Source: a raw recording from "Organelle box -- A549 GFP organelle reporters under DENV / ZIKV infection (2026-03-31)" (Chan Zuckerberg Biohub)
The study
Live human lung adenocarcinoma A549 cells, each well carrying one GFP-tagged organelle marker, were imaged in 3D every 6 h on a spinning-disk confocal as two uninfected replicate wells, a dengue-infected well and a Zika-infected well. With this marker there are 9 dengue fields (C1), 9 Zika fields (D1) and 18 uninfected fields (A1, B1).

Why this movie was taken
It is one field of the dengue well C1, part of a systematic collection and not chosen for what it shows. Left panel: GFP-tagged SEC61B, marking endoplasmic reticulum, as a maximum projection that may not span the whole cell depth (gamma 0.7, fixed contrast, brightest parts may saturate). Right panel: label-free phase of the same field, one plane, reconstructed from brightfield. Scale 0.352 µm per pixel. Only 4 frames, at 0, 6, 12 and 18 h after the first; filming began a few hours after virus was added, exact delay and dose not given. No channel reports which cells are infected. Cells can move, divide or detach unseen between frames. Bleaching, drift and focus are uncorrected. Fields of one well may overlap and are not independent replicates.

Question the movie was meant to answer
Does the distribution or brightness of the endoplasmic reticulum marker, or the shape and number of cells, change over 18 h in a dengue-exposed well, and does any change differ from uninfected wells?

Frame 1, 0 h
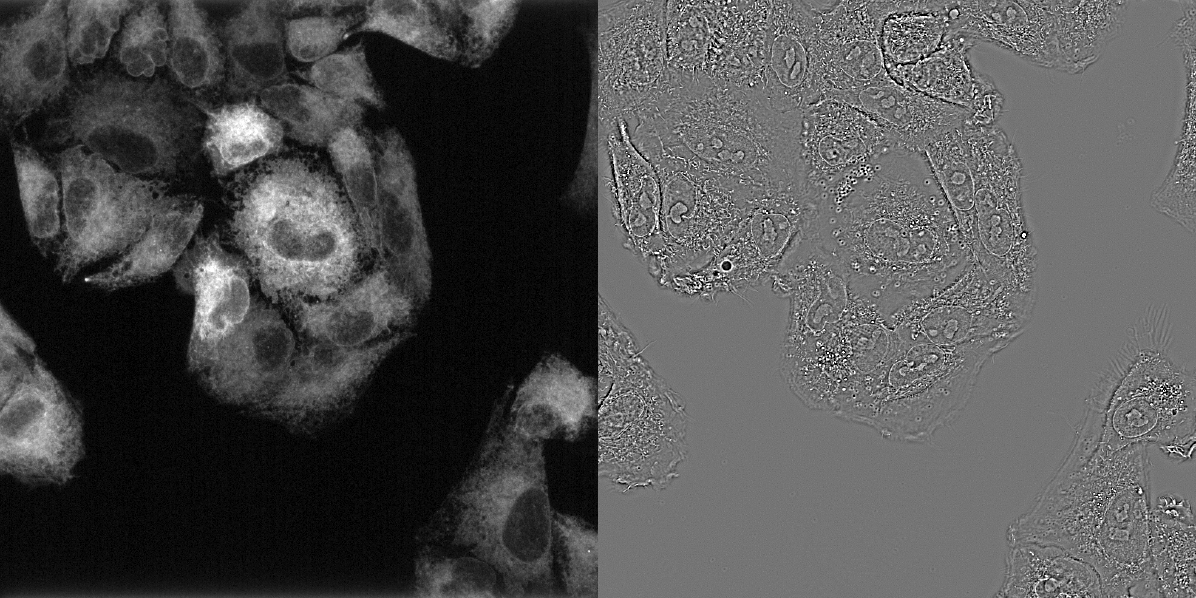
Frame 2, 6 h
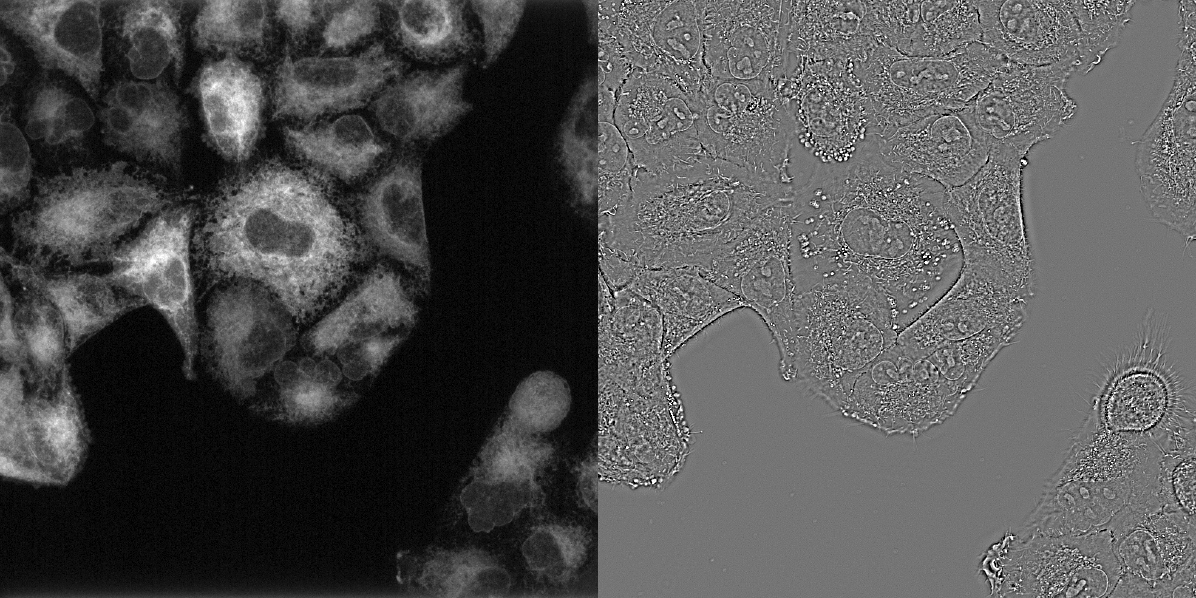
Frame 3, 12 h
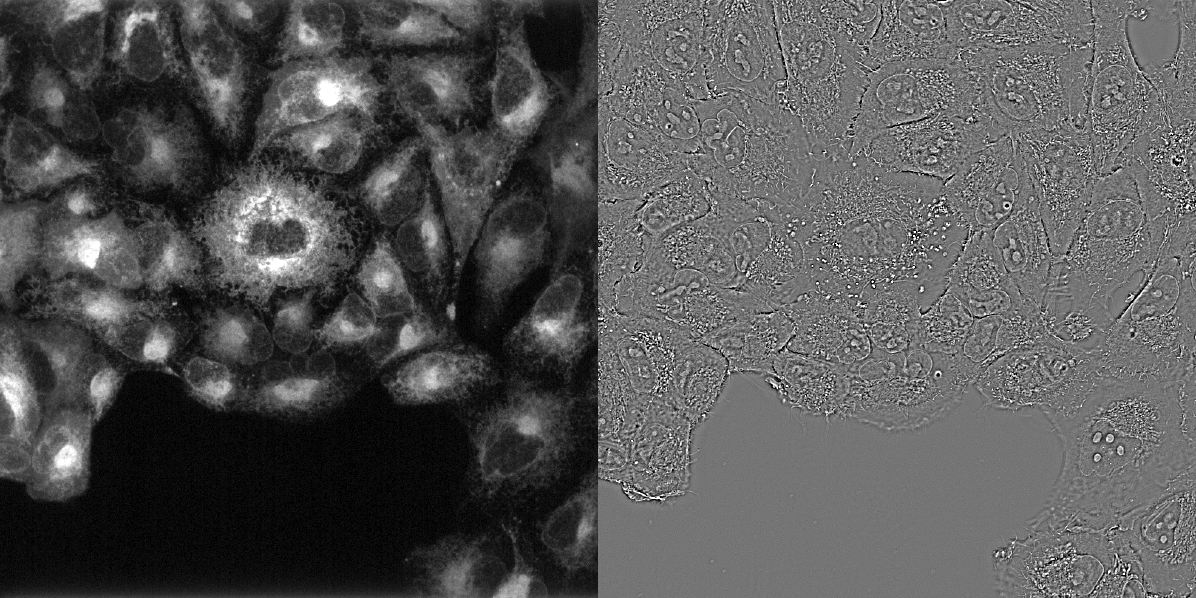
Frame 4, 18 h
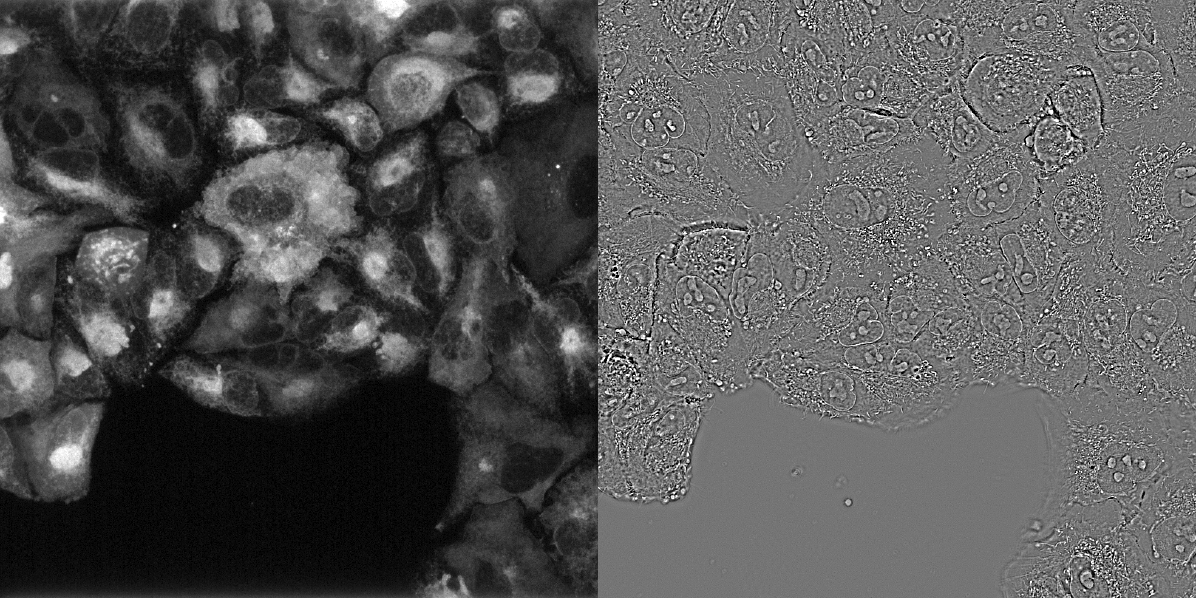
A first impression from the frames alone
ER gathers into one compact juxtanuclear mass per cell between 6 and 12 h and stays there at 18 h. Seen in frames: SEC61B marker spread around the nucleus at 0 and 6 h becomes a compact one-sided mass by 12 h, while the nuclear envelope stays outlined. Compact bright regions number 2, 5, 35 and 32 over time. The sampled uninfected fields hold 0 to 4 up to 12 h and 1 to 8 at 18 h, whereas a second dengue field and a Zika field reach 35 and 27. One uninfected field was as crowded, so density alone is an unlikely cause. Established: flaviviruses concentrate ER membrane into perinuclear replication compartments. Inference: the masses are probably virus-driven. One well per virus and no infection reporter leave plate-position effects open.

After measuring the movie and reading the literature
Dengue-exposed cells gather endoplasmic reticulum beside the nucleus
Between about 6 and 12 hours into filming, cells in the dengue and Zika wells, but not in the uninfected wells, packed part of their endoplasmic reticulum into dense clumps, usually beside the nucleus (19 of 24 late infected image patches against 0 of 24 uninfected), which fits the known way these viruses build replication sites.

What cannot be tested comes first: no channel shows which cells are infected, each virus has one well, and there is no inactivated-virus control. The cause is therefore inferred. The difference between the sampled wells is seen.

At 0 and 6 h SEC61B fills most cells of the dengue field as a spread endoplasmic reticulum (ER). At 12 and 18 h most of the smaller cells carry a dense mass at one side of the nucleus, often in a notch. I scored 72 shuffled, brightness-normalised random patches: a compact mass was present in 19 of 24 infected patches at 12-18 h, 0 of 24 uninfected patches at those times, 0 of 12 infected patches at 0 h and 1 of 12 uninfected at 0 h. I had seen the movies before, so blinding was partial. A detector agrees: 2, 5, 34, 30 regions over time in the main movie, similar rises in a second dengue and a Zika field, and at most 5 in three uninfected fields. Looser settings raise control counts to 15 but never to the infected level.

Crowding fails as an explanation, since a control field 87% covered shows no masses. A maximum projection can make thick regions look bright and may miss part of the depth; without the stack this is not fully excluded. It would have to act on infected wells only, and rounded control cells show no such clump. Saturation and repeated frames do not explain it. Signal outside the masses falls by 18-22% in infected fields and 7-12% in controls, while total signal falls similarly. That fits redistribution of existing marker, with bleaching uncorrected.

The first reader's wording needs narrowing. 'One mass per cell' holds for many small cells only. Large cells show bands or rings and Zika cells several globules. Masses hold under 10% of the signal in the main movie, so a peripheral network remains. Persistence is of the population; single masses were not tracked.

The best explanation, about 85% likely, is the known concentration of ER into flavivirus replication compartments. The nearest paper opened, PMC10754076, films an ER marker converging beside the nucleus in Zika-infected HeLa cells from about 16 h, with viral proteins and double-stranded RNA inside, and states that dengue does the same. PMC7708840 shows a dense Sec61beta crescent on viral RNA. Stress-induced or reporter-driven whorls, and well position, stay open.

The finding is real, repeats in every infected field opened, and is already known. Only the A549/SEC61B setting is added.

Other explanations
1. Well-position or handling difference (C1/D1 versus A1/B1): about 5%. Cannot be excluded with one well per virus; both control wells agree and both virus wells change.
2. Infection-triggered ER stress, or aggregation of the overexpressed SEC61B reporter, without the masses being replication sites: about 8%. Rings and globules in some cells may be of this kind. Needs viral stain or electron microscopy.
3. Crowding or cell thickening: about 1-2%. Crowded control fields lack masses, and rounded control cells show even signal or a peripheral rim rather than a juxtanuclear clump.
4. Ordinary one-sided perinuclear ER in projection: present in controls as broad reticular patches, but 0 of 24 late control patches scored as compact.
5. Focus, saturation, display or repeated-frame artefact: under 1%.

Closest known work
Nearest: PMC10754076 (opened, passages read). Live ER marker in Zika-infected HeLa cells: clusters grow, merge and converge into perinuclear main replication compartments, rising from 16 h after infection, in >80% of infected cells at 32 h, with NS proteins and dsRNA; dengue stated to do likewise (Fig. S2B-E, text only, figure not seen). Differs: RR-mNeonGreen, HeLa, super-resolution, antigen stained.
PMC7708840 (opened, passages): Sec61beta-GFP in fixed Zika-infected U87 cells at 48 h, dense central ER crescent overlapping dsRNA. Same marker protein; fixed, other cell type.
PMC9640912 (opened, passages): live dengue imaging, perinuclear ER intensity rises with infection. Differs: here mean cell signal does not rise over controls.
PMC11915877 (abstract only): Japanese encephalitis virus NS1 concentrates perinuclear ER.
PMC8041242 (abstract only), PMC8435300 (abstract only): ER-derived flavivirus replication compartments.
Left as new: only the A549/SEC61B setting with matched dengue, Zika and uninfected wells.

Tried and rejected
Crowding, saturation and repeated frames, detector dependence (seven settings) and brightness gain rejected as causes. Unhelpful or contrary: whole-cell inequality and top-5% share separate the groups only weakly, because very bright cells raise them (top 5% share is 0.169 in ZIKV_6 at 12 h and also 0.169 in uninfected2_2 at 0 h); texture inside masses does not differ from control regions; phase gives no clear counterpart; ring contrast can be as high in the few control regions, which are small bright bodies (up to 8x). Cells were not tracked across 6 h gaps, so 'the same mass stays' is not shown. No 3D stack was available.

